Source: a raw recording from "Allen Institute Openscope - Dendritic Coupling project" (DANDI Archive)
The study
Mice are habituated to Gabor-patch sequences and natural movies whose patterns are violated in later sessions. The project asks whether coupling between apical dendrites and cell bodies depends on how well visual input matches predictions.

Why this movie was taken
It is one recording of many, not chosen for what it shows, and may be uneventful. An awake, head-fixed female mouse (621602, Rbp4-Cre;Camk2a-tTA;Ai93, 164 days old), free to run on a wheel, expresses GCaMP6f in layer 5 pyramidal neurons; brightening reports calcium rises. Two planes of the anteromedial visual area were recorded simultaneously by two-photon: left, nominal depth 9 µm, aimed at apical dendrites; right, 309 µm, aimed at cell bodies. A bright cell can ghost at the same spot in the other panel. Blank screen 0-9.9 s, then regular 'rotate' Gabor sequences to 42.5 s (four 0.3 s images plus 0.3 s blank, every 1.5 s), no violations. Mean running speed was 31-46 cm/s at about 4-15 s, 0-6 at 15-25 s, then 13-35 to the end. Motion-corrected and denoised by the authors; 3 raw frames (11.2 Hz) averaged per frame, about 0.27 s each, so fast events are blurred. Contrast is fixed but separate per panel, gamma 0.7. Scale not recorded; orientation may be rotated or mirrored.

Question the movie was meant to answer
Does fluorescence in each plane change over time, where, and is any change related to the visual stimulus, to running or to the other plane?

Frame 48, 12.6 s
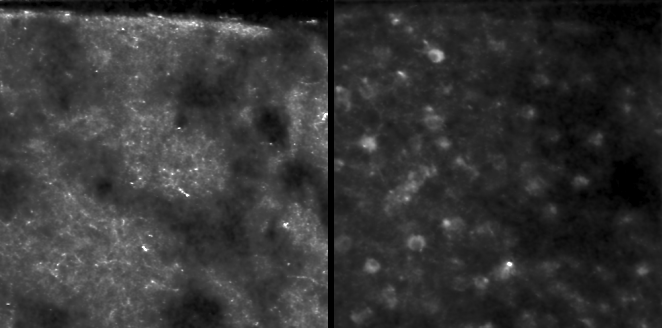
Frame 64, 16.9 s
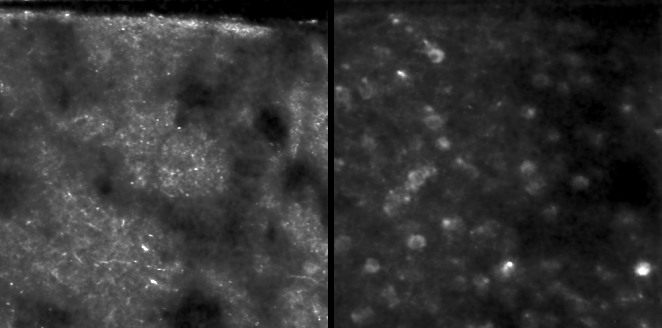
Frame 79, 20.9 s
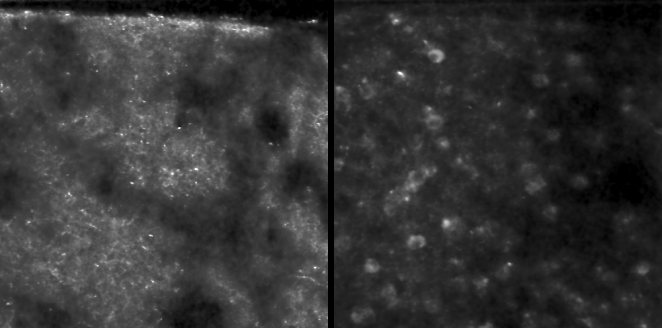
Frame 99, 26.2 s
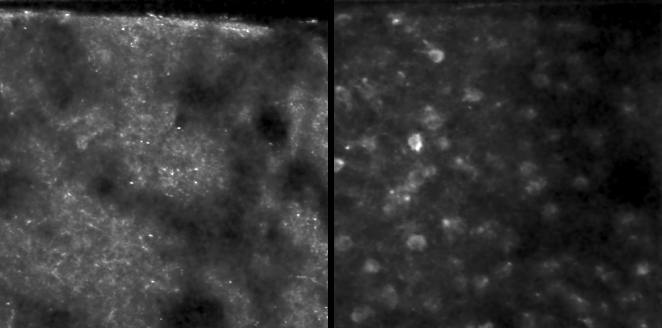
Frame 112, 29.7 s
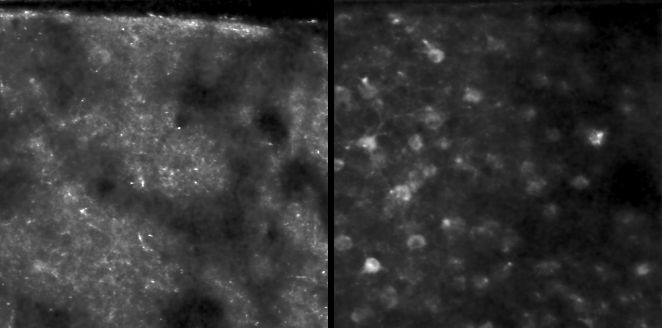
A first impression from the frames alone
One layer 5 cell is lit mainly when running and Gabors occur together. Seen: the left-hand cell is faint during running on the blank screen (about 4-8 s) and starts to rise just before the Gabors. It is strongly lit at 10.7-14.5 s (running plus Gabors), fades to nearly invisible at 19-24 s (still, Gabors continuing), and is lit again from 27.8 s to the end (running plus Gabors). No other cell follows the two conditions this closely. Known: locomotion raises the gain of visual responses in mouse visual cortex. Inference: the cell may need both inputs, or may follow arousal slowly. The notes judged stimulus and running separately and did not test the conjunction. The rise begins slightly before stimulus onset, only two on-periods exist, and this cell was picked out after looking at many.

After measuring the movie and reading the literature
One cell active when running meets patterns
In one mouse, a single deep visual-cortex neuron was bright mainly while the animal ran and patterned images were on screen, and fired once as running began three days earlier, but with only one five-second stretch of blank-screen running we cannot tell whether it needs both or follows its own running-related bursts.

What cannot be tested comes first: a need for both inputs requires repeated running on a blank screen, and there is one such epoch, 5.2 s long, in the three same-mouse movies. The conjunction is therefore unproven.

The observation is real, for one cell of 46 active sites. It is dim in blank running (dF/F 0.18), bright in the first running-with-Gabor period (1.38), at baseline in Gabor-still (0.02) and strongly active in the second running-with-Gabor period (2.37). No other site shows this in both bouts; its alignment with running x Gabor beats best-of-46 nulls, and it ranks first in the first 24 s alone.

The same soma and process are found three days earlier. The cell is flat in blank-still and about 28 s of Gabor-still, then fires one fast transient as running starts during Gabors. So Gabors at rest fail to drive it in 2 of 2 usable movies, and it is active in 3 of 3 running-with-Gabor episodes. But 13 of 42 sites are active around that transient, so it may belong to a general arousal change.

Evidence for a conjunction: blank running has 0 of 20 upward steps against 17 of 84, and none of 48 overlapping running-Gabor windows is as quiet. Run onset on the blank screen gave no transient. The first steep rise comes within a frame of Gabor onset. Evidence against: the rise starts about a second before the Gabors, activity declines for several seconds while both conditions hold, it was already decaying at clip start with neither, and eight bursts are not locked to the stimulus cycle. Speed with a time trend explains R2 0.62, the conjunction alone 0.61, and adding the product 0.77; two bouts cannot decide.

Could the data handling have made it? Averaging three frames and denoising blur onsets by at least one 0.27 s frame, so "before" and "within a frame of" onset are only that exact; they cannot create seconds-long brightening. Fixed contrast clips peaks. The excerpt, with a single blank-running epoch at the very start of the session, could by itself have produced an apparent conjunction. Distant background explains more of the trace than shifted controls (0.69-0.71 against 0.58), so a plane-shift contribution is not excluded, though the contrast keeps its sign after removal. Crosstalk from the shallow plane is ruled out.

Context-dependent running effects are known in V1 (PMC5030095), and running tuning in AM is diverse (PMC8967903). What is left is one suggestive AM cell. Best reading: a running- or arousal-linked layer 5 neuron; cause untested.

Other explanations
1. True conjunction (running gates a visual response), about 30%. For: the points against, above; the product regressor raises R2 from 0.62 to 0.77 over speed+Gabor+time, with autocorrelated data and two bouts. Against: one blank-run epoch, pre-onset rise, decay during the conjunction, no stimulus locking.
2. Slow state or session drift plus a chance burst near 10 s, about 12%. For: time alone R2 0.44, speed+time 0.62, equal to the conjunction alone at 0.61; 12 of 46 sites meet the criterion in the second bout. Against: day-161 event at running onset.
3. Axial motion, about 5%, not excluded. For: components of distant inactive background explain 0.69-0.71 of the trace against a circular-shift 95% limit of 0.58, and whole-field components 0.78; background in late blank-run and first Gabor-run is barely alike (r 0.10-0.12), so an equal plane in both is not shown. Against: after removing distant background the contrast shrinks but keeps its sign (late blank-run -159 or -210, first Gabor-run +75 or +108, Gabor-still -43 or -31, second +33 or +37); rises take two or three frames; soma and process brighten together (r 0.78-0.91).
4. Shallow-plane crosstalk, under 1%: the same-spot shallow signal has slope 0.17, r 0.94, so the ghost goes the other way.
5. Astrocyte, about 2%: in rec_15983491 the rise takes two frames, the fall is half done in about 0.5 s, and a dark-centred ring is visible.

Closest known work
Nearest: PMC5030095 (Pakan 2016, opened by passage): V1 layer 2/3-4 excitatory cells are significantly locomotion-responsive in 47% during gratings and 28% in darkness. Same: running effects depend on visual context. Differs: area, layer, darkness rather than blank screen, population statistics. Left as new: only one example cell in AM layer 5, conjunction unproven.
PMC8967903 (opened by passage): includes AM and Rbp4 layer 5; running tuning diverse, often negative on average in AM, an effect specific to stimulus periods; population level.
PMC5946730 (Dipoppa 2018, opened by passage): V1; diverse running effects on pyramidal baseline on a gray screen, average increase of sensory responses.
PMC11281783 (opened by passage): acetylcholine signals locomotion state and increases layer 5 responsiveness in visual cortex; a possible mechanism, not tested here.
PMC6565743 (opened by passage): running-with-touch neurons in barrel cortex, fewer in layer 5.
PMC6974354 (abstract only): V1 layer 5 soma-dendrite coupling independent of visual stimulation and locomotion.

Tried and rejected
Gabor-phase locking: no peak standing out at 1.5 s (3-4 s stronger); phases of 8 bursts not clustered. Low-pass running as a slow arousal proxy, tau 0.5-8 s: R2 at most 0.27, so a simple leaky running signal fails. Axial test repeated with distant inactive pixels: did not clear the movie as cleanly as the first test suggested. Correction: I had said that another site outranked this cell in the first 24 s; that top site is this cell. Crosstalk and astrocyte identity tested above. Whole-field brightness does not follow the cell.

